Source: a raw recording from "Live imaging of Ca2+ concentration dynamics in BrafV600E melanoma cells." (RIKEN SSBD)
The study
The authors ask what triggers Ca2+ transients in mouse tumour cells, used as a proxy for prostaglandin E2 secretion. The collection combines intravital two-photon GCaMP6s imaging, wide-field imaging of cultured cells, and whole-mouse bioluminescence of tumour promoter reporters.

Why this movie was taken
It is one of the bioluminescence recordings comparing tumour genotypes. Anaesthetised mice, four per row in two rows, bear subcutaneous BrafV600E melanomas expressing Akaluc luciferase from a cAMP-response-element (CRE) promoter (inferred from the file name; the archive files it under NFAT). Ptgs1/Ptgs2 (COX-1/COX-2) double-knockout tumours, day 4, are paired with parental tumours on the opposite flank (inferred); which side is which is not recorded. The upper row may have had a COX inhibitor, daily flurbiprofen axetil (inferred). AkaLumine was injected intraperitoneally before imaging, exact delay unknown. Left: reflected light. Right: bioluminescence, black through red and yellow to white; cells are not resolved. 20 frames, 70 s apart, 0 to 22.2 min; pixel size unknown; fixed contrast. Light also depends on substrate delivery and clearance. Isolated specks are noise; the brightest spots saturate, and dark notches or streaks to their right are artefacts.

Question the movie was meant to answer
Does CRE reporter light differ between tumours of the two genotypes, and between the two rows of mice?

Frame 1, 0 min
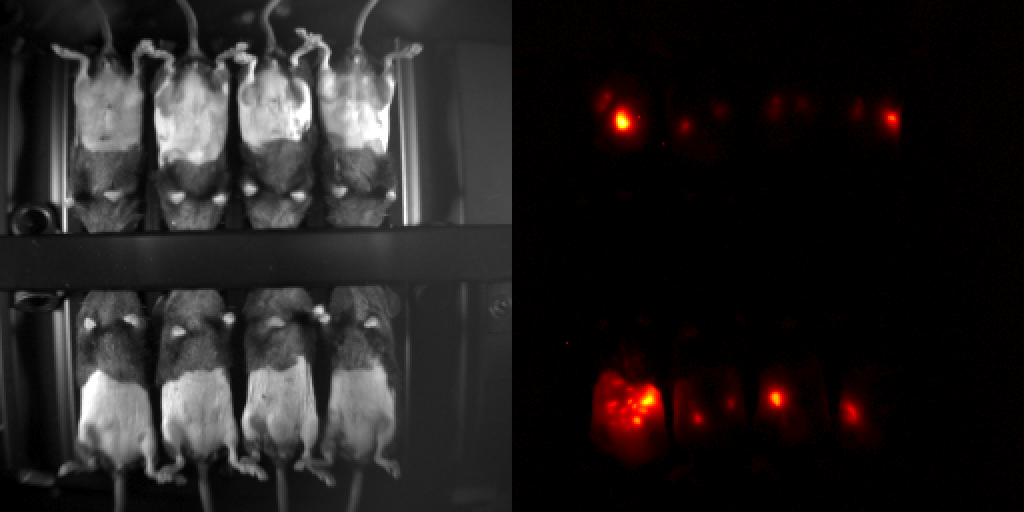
Each flank focus is a day-4 melanoma whose cells make Akaluc when CRE-binding transcription factors are active. Tumour cells normally use COX-1 and COX-2 to start converting arachidonic acid into prostaglandins, including PGE2. From other work, PGE2 acting on EP2 or EP4 receptors raises cAMP, and PKA then phosphorylates CREB. Double-knockout cells cannot make their own PGE2, but they could still respond to PGE2 from host stroma or a nearby tumour, or to other cAMP-raising ligands. The inhibitor, if given to the upper row, should reduce host supply too.

Akaluc needs AkaLumine, ATP and oxygen to emit light, so each focus reports accumulated enzyme, live cell number and substrate delivery together. Reporter transcription takes hours, so changes within 22 minutes will mostly follow substrate.

Substrate has already reached the tumours. Several mice show paired foci of unequal strength, most clearly the outer two of the upper row, while the third mouse of the lower row has one dominant focus. The brighter flank is not consistent, and genotype by side is unrecorded. The first lower mouse glows across its trunk with many foci, probably from dispersed tumour cells or unusual substrate distribution, making it a poor basis for comparing rows.

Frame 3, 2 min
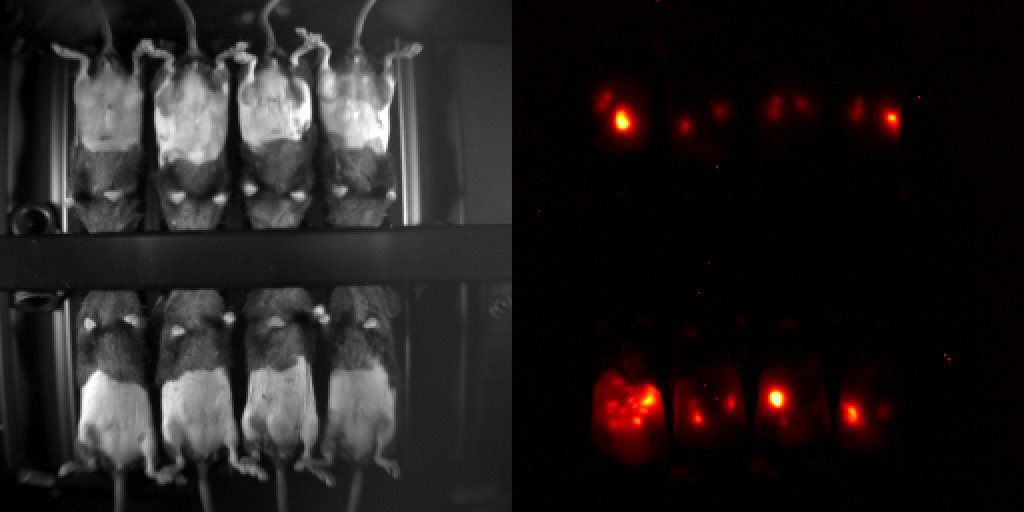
AkaLumine is probably still building up in most tumours, as absorption from the peritoneum and delivery by blood outpace clearance. The lower row's second to fourth mice brighten about three-fold or more, the weaker upper foci rise two- to four-fold, and even the fourth upper mouse's strong focus nearly doubles. Two minutes is too short for CREB-driven transcription and translation to add much Akaluc, so this rise is poor evidence of a new cAMP response.

Partners in one mouse share a circulation, yet they do not fill in step. In the second lower mouse the weaker tumour gains faster than its partner, and in the fourth upper mouse the imbalance falls from about 26-fold to 11-fold. In the fourth lower mouse a faint focus emerges opposite the dominant one, so a weak tumour there was below detection earlier. Local delivery therefore shapes flank differences too, and a flank ratio taken this early is not a clean measure of reporter.

The first lower mouse keeps nearly the same total light, but not because its substrate is at balance everywhere: its brightest foci dim slightly while a lower deposit brightens by about half. That would fit an earlier start, with substrate already shifting between compartments.

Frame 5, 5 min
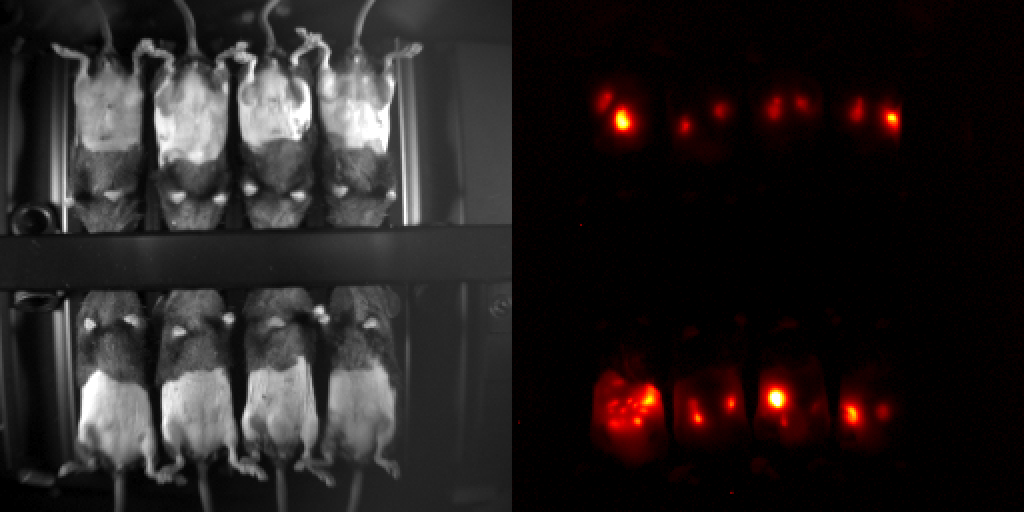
AkaLumine is still accumulating in most tumours, and it is probably still spreading through the body as well. In the lower row's second and third mice, most of the diffuse trunk glow rises along with the tumours, so there is no sign yet of an emptying peritoneal depot. Some of that glow is probably tumour light scattered in tissue and escaping through shaved skin, since the dark fur absorbs it. In other work AkaLumine also gives a liver signal in mice that carry no luciferase (PMC7660630, PMC8803776).

The third lower mouse's dominant tumour keeps rising into saturation, so its gains are underestimated. A smaller focus beside it doubles, and a very faint one appears on its opposite flank. The weaker foci of the upper row roughly double, and the fourth lower mouse's weaker tumour rises nearly four-fold. Weak tumours catching up suggests that slower delivery, from poorer perfusion or a smaller vascular bed, exaggerated the early flank differences, although lower Akaluc content could explain much of what remains.

The first upper mouse's strong focus has stopped gaining, and the first lower mouse's brightest focus slips slightly while its lower deposit brightens by half again. These two mice appear further along in substrate delivery than their neighbours.

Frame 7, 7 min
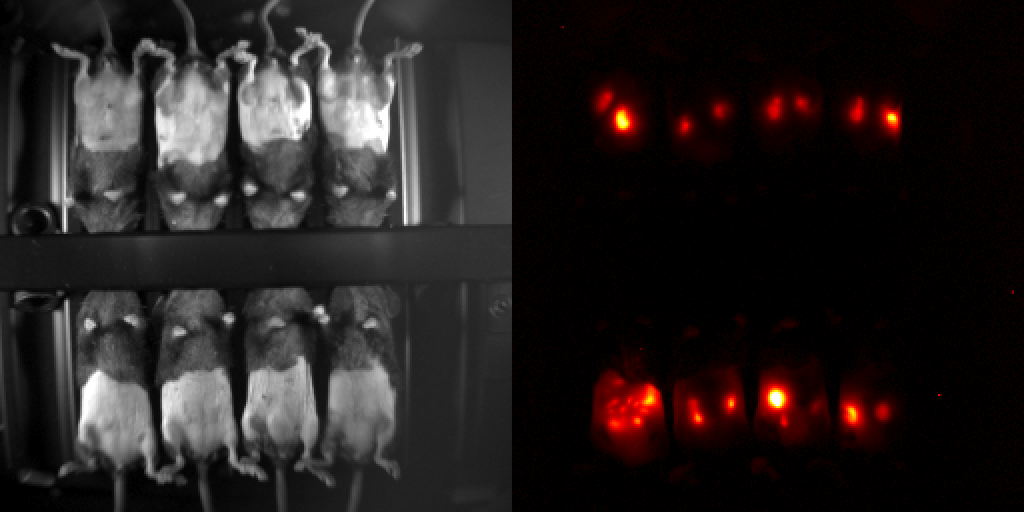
The tumours are now at different stages of the same substrate cycle rather than at a shared steady state. The first upper mouse's strong focus has begun to dim, by about a tenth, as if AkaLumine is leaving or being used there faster than it arrives, while the weaker foci of the third and fourth upper mice gain about half or more. Partners are therefore still converging: the fourth upper mouse's imbalance falls from about six-fold to four-fold. What remains could reflect total Akaluc, meaning CRE-driven expression multiplied by live cell number, but uneven delivery is still plainly contributing.

In the lower row, the fourth mouse's weaker tumour gains about 80% while its partner is almost level. The second mouse's two tumours also separate in behaviour, one nearly holding and the other rising by some 40% to overtake it. The third mouse's dominant tumour is saturated at its core, but its unsaturated halo is still growing by about a tenth, so it is approaching its peak. In the first mouse the brightest focus fades while the lower deposit gains about 30%, so falling and filling compartments coexist in one animal.

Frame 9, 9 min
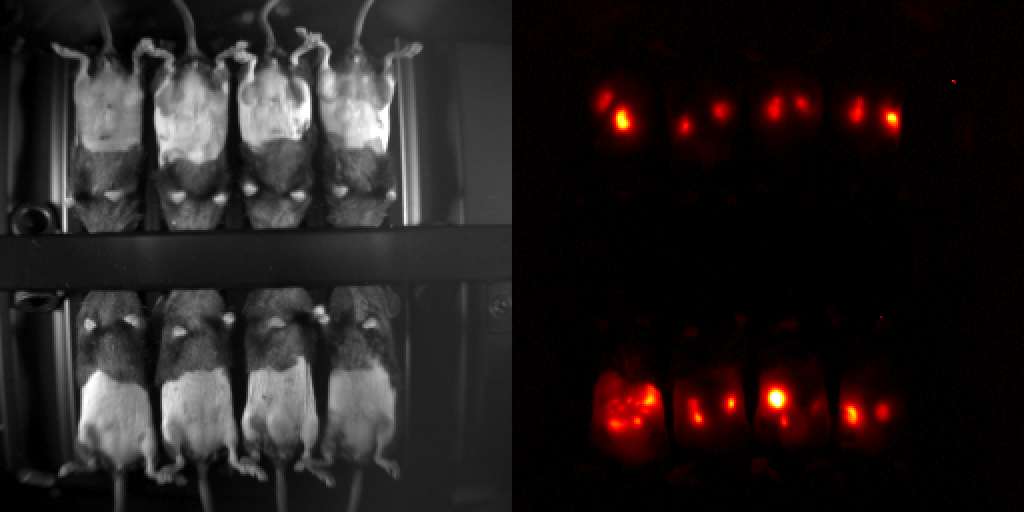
Supply and loss of AkaLumine now balance in only a few tumours. The fourth lower mouse's dominant focus holds level, and the third's saturated tumour has stopped expanding, as if each were at its peak. The fourth lower mouse's weaker tumour still gains more than a third and the third upper mouse's pair about a quarter, so slow delivery continues to separate partners. The first upper mouse's strong focus loses another tenth. The second upper mouse's initially weaker focus has drawn level with its partner, so which side looks brighter can depend on when the mouse is viewed.

Where light is level, enough substrate may be present for Akaluc to work near its maximum. In cultured cells Akaluc saturates at about 20 micromolar AkaLumine (PMC8803776). Light would then track active enzyme more closely, but a level trace can equally be the brief crossing point between filling and clearing.

The opposite trends within single animals make a change in body-wide oxygen or anaesthesia an unlikely main cause, because that should move partners together. Without a genotype key, none of this shows or excludes an effect of losing COX-1 and COX-2.

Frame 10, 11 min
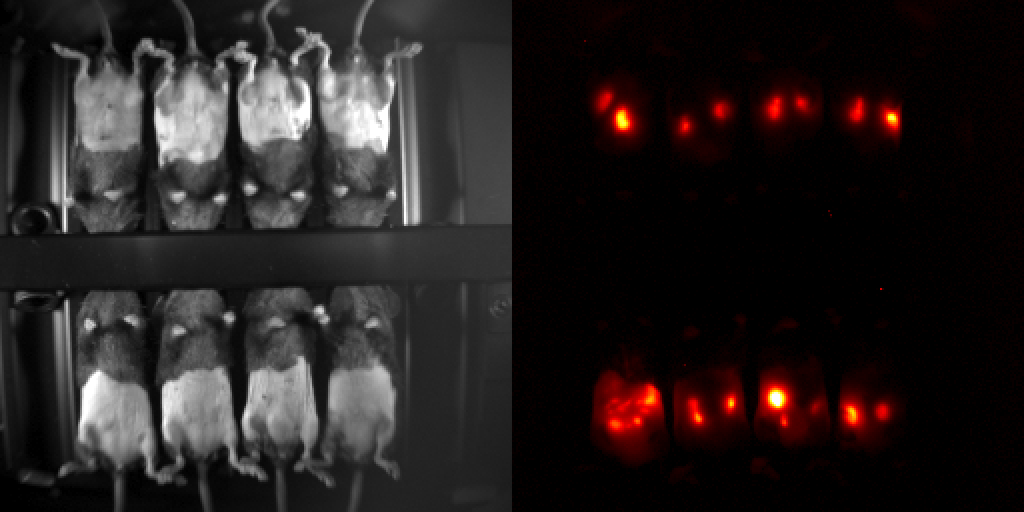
The tumours keep drifting apart in their substrate phase, although over this single 70 s step most changes are small. The first upper mouse's strong focus loses about 5%, continuing its decline, while the fourth lower mouse's weaker tumour gains about 14%. Most other foci move little beyond flicker. The first lower mouse's trunk light is down by roughly a tenth since the start and still slipping, which supports slow substrate loss, even though its lower deposit is still brighter than before.

These shifts say nothing direct about cAMP signalling. Akaluc already made would probably outlast a brief change in PKA or CREB activity, so the reporter integrates hours of signalling and would miss short pulses of PGE2.

The first upper mouse's strong focus lies near the midline, with the weaker one to one side, so the two are not a clean flank pair. They could be displaced opposite tumours or two parts of one tumour, which makes that mouse weaker evidence for a genotype difference.

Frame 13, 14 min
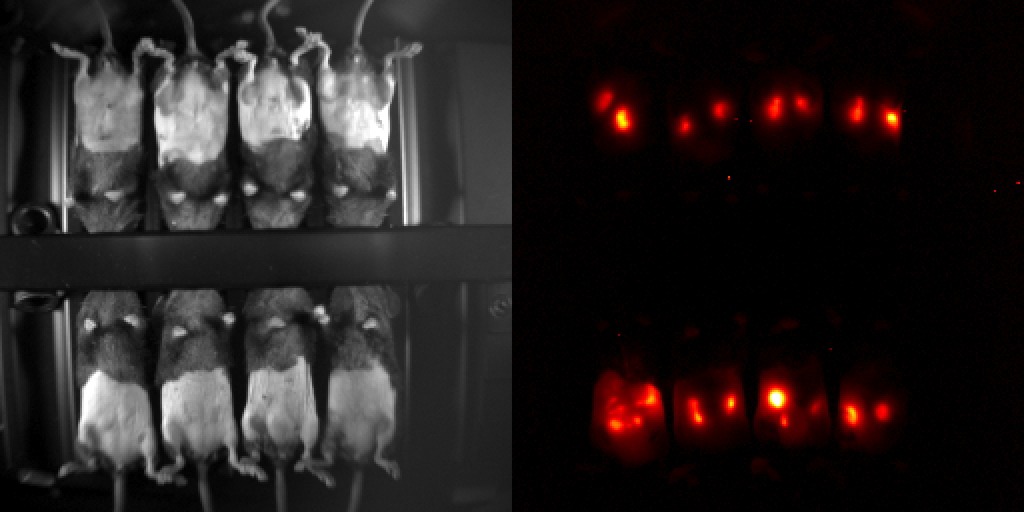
Substrate is now probably ebbing from some tumours while others still fill. The first upper mouse's strong focus falls by about a fifth in three minutes, and the halo of the third lower mouse's saturated tumour shrinks by about a tenth, so that tumour is past its peak. Over the same time the third upper mouse's pair and the fourth lower mouse's weaker tumour gain about a fifth or more. Loss in one tumour and gain in another argue against a common change in oxygen or camera response.

The first lower mouse is reorganising more than fading. Several small central foci dim, shift or merge, while its lower deposit brightens by about a fifth and its body stays still. Fixed tumour deposits should change brightness without moving, so material moving in the gut or peritoneal space is at least as likely a source.

The ears offer a weak check on substrate outside the tumours. Their glow has slipped slightly from its highest level at 7 to 9 min, as falling circulating AkaLumine might produce, though scattered tumour light or autoluminescence could contribute. It remains stronger in the lower row. Shaved trunks overlap more: the fourth lower mouse is no brighter there than some upper mice. A brighter lower row cannot by itself be credited to more PGE2, cAMP and CREB activity without the inhibitor.

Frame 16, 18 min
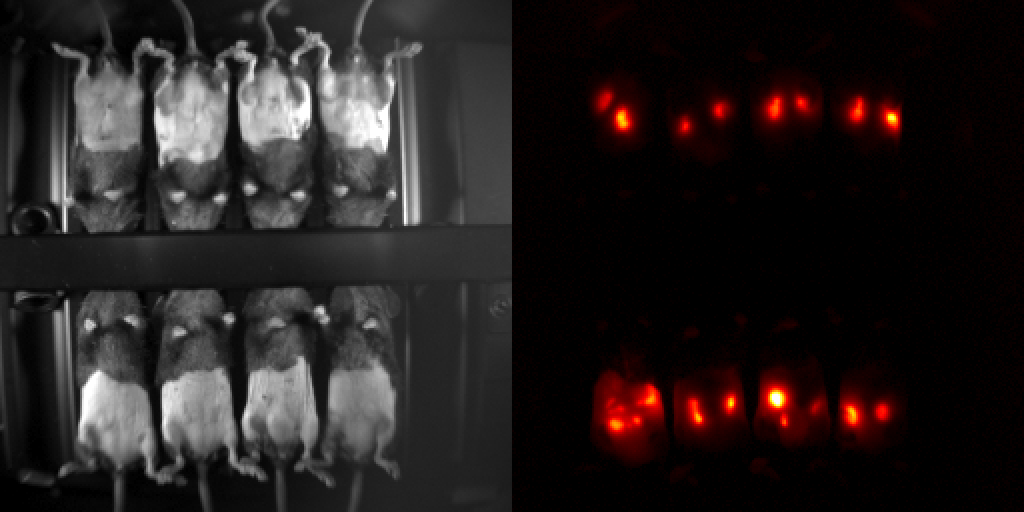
Two tumours are clearly losing light while weaker ones still gain, so no single body-wide balance of AkaLumine explains the pattern. The first upper mouse's strong focus falls by about a sixth, and the halo of the third lower mouse's dominant tumour shrinks by about as much. The fourth lower mouse's weaker tumour, both tumours of the second lower mouse and the third upper mouse's pair rise by about a tenth to a quarter. The fourth upper pair and the fourth lower mouse's dominant focus hold. In the first lower mouse the diffuse glow slips by a few per cent while the lower deposit gains about 20%.

Where a double-knockout tumour would get its cAMP-raising signal also matters. In other work the lung is the main site that breaks down prostaglandins after birth (PMC12698598), so PGE2 acts mainly near its source, and a parental tumour on the opposite flank probably supplies little through blood. Stroma may not fill the gap either: BrafV600E tumours lacking both COX enzymes contain markedly less PGE2, so tumour cells are the dominant source (PMC4597191). Reporter light from a knockout tumour would more likely reflect residual stromal PGE2, other cAMP-raising ligands or basal promoter activity, and this movie cannot separate these.

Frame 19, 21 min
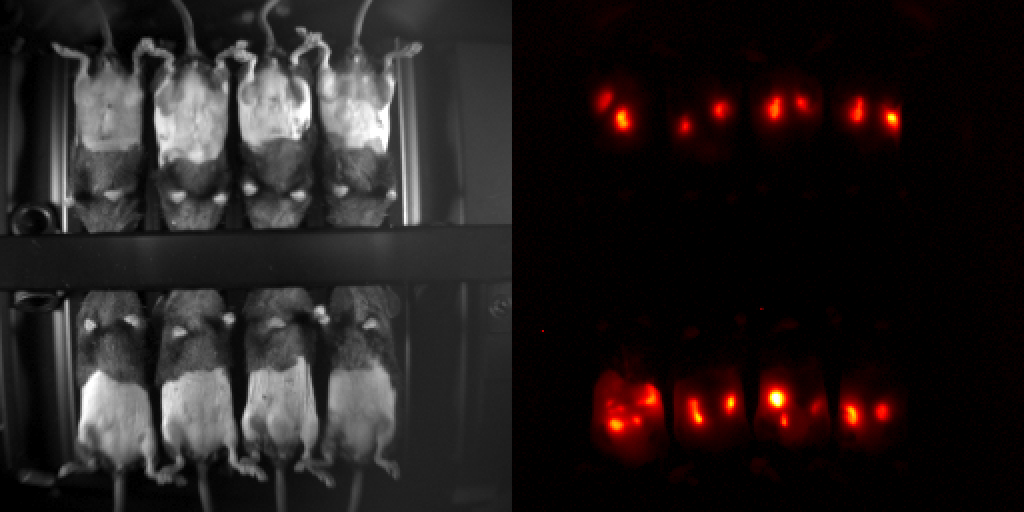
AkaLumine continues to ebb from the tumours that peaked first. The first upper mouse's strong focus and the third lower mouse's dominant tumour each lose about a tenth, and the fourth upper mouse's brighter focus now softens too. The second lower mouse's left tumour moves the other way, up about 16%. The first lower mouse's trunk glow keeps slipping by a few per cent, consistent with slow substrate loss.

Most mice have two clearly glowing foci. If each pair is one parental and one double-knockout tumour, knockout cells still make Akaluc, so losing COX-1 and COX-2 does not abolish CRE reporter output. The upper row also glows, despite possible COX inhibition. COX-independent inputs are plausible. ERK, which BRAF drives, activates MSK kinases that phosphorylate CREB at the site PKA uses, although without recruiting CBP and p300 efficiently as PKA does (PMC4901046). Melanocortin receptors raise cAMP in melanocyte-lineage cells, and residual host PGE2 or promoter leak could contribute.

Whether COX loss lowers the signal needs the genotype key and normalisation to cell number. In other work double-knockout BrafV600E tumours were smaller even before adaptive immunity should act (PMC4597191), so a dimmer knockout could simply hold fewer cells.

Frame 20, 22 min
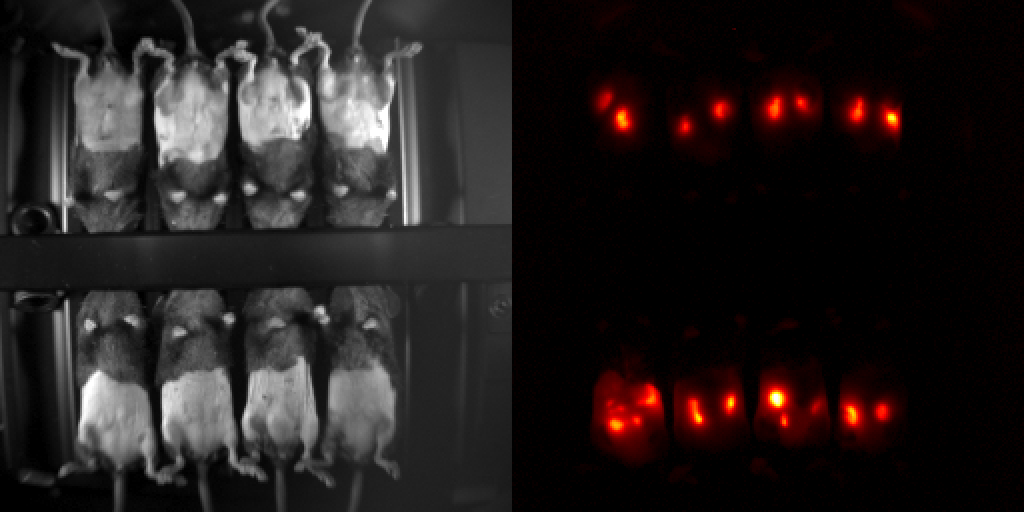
The tumours end the recording still in motion, not at a plateau, although only the clearest trends show in one 70 s step. The first upper mouse's strong focus loses about 4%, and the third lower mouse's dominant tumour loses about 6%, its saturated core having nearly gone. Most other foci stay within flicker. Both declining tumours were among the brightest early on, as expected if AkaLumine clears first where it arrived first.

Substrate delivery best explains the early rise and these staggered declines. One late feature is less easily dismissed: the second lower mouse's left tumour had nearly levelled off at 5 to 11 min, then climbed faster to its highest level now, while its partner rose only slowly. Late filling of a poorly perfused lobe is likelier than newly made Akaluc, but the light alone cannot separate them.

The fourth upper mouse's brighter tumour lies at the very edge of the body, where its glow is cut off abruptly. Part of it may face away from the camera, so its imbalance with its partner is uncertain in size.

The lower row ends with more total light in its mice, but the fourth barely exceeds the brightest upper mouse. COX inhibition above could produce this, and so could substrate or tumour burden. The inference that knockout cells retain CRE activity still depends on the unrecorded pairing.

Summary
The melanoma cells make Akaluc when CRE-binding factors such as CREB are active. Their light also depends on viable cell number, AkaLumine, ATP and oxygen. Tumours glow from 0 min, and most foci brighten steeply by 5 min, when the fourth lower mouse's second focus has become clear. Substrate delivery probably explains this rise, because new reporter expression takes hours.

The tumours then follow staggered courses, with no common plateau. The first upper mouse's dominant focus peaks near 5 min and loses more than half its light by 22 min. The third lower mouse's saturated tumour peaks at about 7 to 9 min, and its unsaturated halo then falls by about 40%. The fourth upper mouse's bright focus rises until about 13 min and softens slightly. The fourth lower mouse's dominant focus holds from about 6 min, while its partner, the third upper pair and the second lower pair gain late into the recording. Companion CRE recordings show the same kind of cycle: most tumours peak 5 to 10 min into imaging and lose about half or more by 44 min. The first lower mouse slowly loses trunk light throughout, while one lower deposit brightens about six-fold.

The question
The movie does not answer the genotype question, and it answers the row question only weakly. Flank ratios depend on time: from 0 to 22 min they fall from about 34-fold to 5-fold in the first upper mouse and from 26-fold to 2-fold in the fourth, reverse in the second, and stay near two-fold in the third. No genotype key exists. If each pair contains one knockout tumour, paired light means COX loss does not abolish reporter output. Knockout BrafV600E tumours also start smaller in other work (PMC4597191), so cell number is a serious confound.

At 22 min each lower mouse gives more total light than any upper mouse, but the fourth only marginally, the first is anomalous, and individual tumour foci overlap between rows. Inhibitor treatment, tumour burden and substrate supply remain confounded. An answer needs the key, tumour cell number, a constitutive luciferase control and comparison of each tumour's peak rather than one time point.

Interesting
1. Paired tumours follow different time courses (0, 5 and 22 min), although they share one circulation. Young tumours may fill slowly because their vessels are immature: with another luciferin, subcutaneous tumours peaked later in the first days after implantation (PMC2910476). I am confident of the different courses, less of their cause. Intravenous AkaLumine, perfusion imaging and a constitutive luciferase would test this.

2. The first lower mouse's small central foci dim, shift and merge between about 5 and 14 min, while a lower-left deposit brightens and the body stays still. Substrate-bearing material moving in the gut or peritoneum fits this better than fixed deposits of dispersed tumour cells, though uneven supply to such cells is not excluded. The reorganisation is real, but its source is uncertain. Repeat injection, a tumour-free control and imaging of dissected organs would distinguish them.

3. The second lower mouse's left tumour nearly levels off at 5 to 11 min, then climbs about half as high again by 22 min, while its partner rises more slowly. Late filling of one lobe is the likeliest cause, but continued Akaluc synthesis or a local perfusion change could contribute. I am confident of the late climb, not of its cause. A constitutive luciferase in the same cells and perfusion imaging would separate supply from expression.

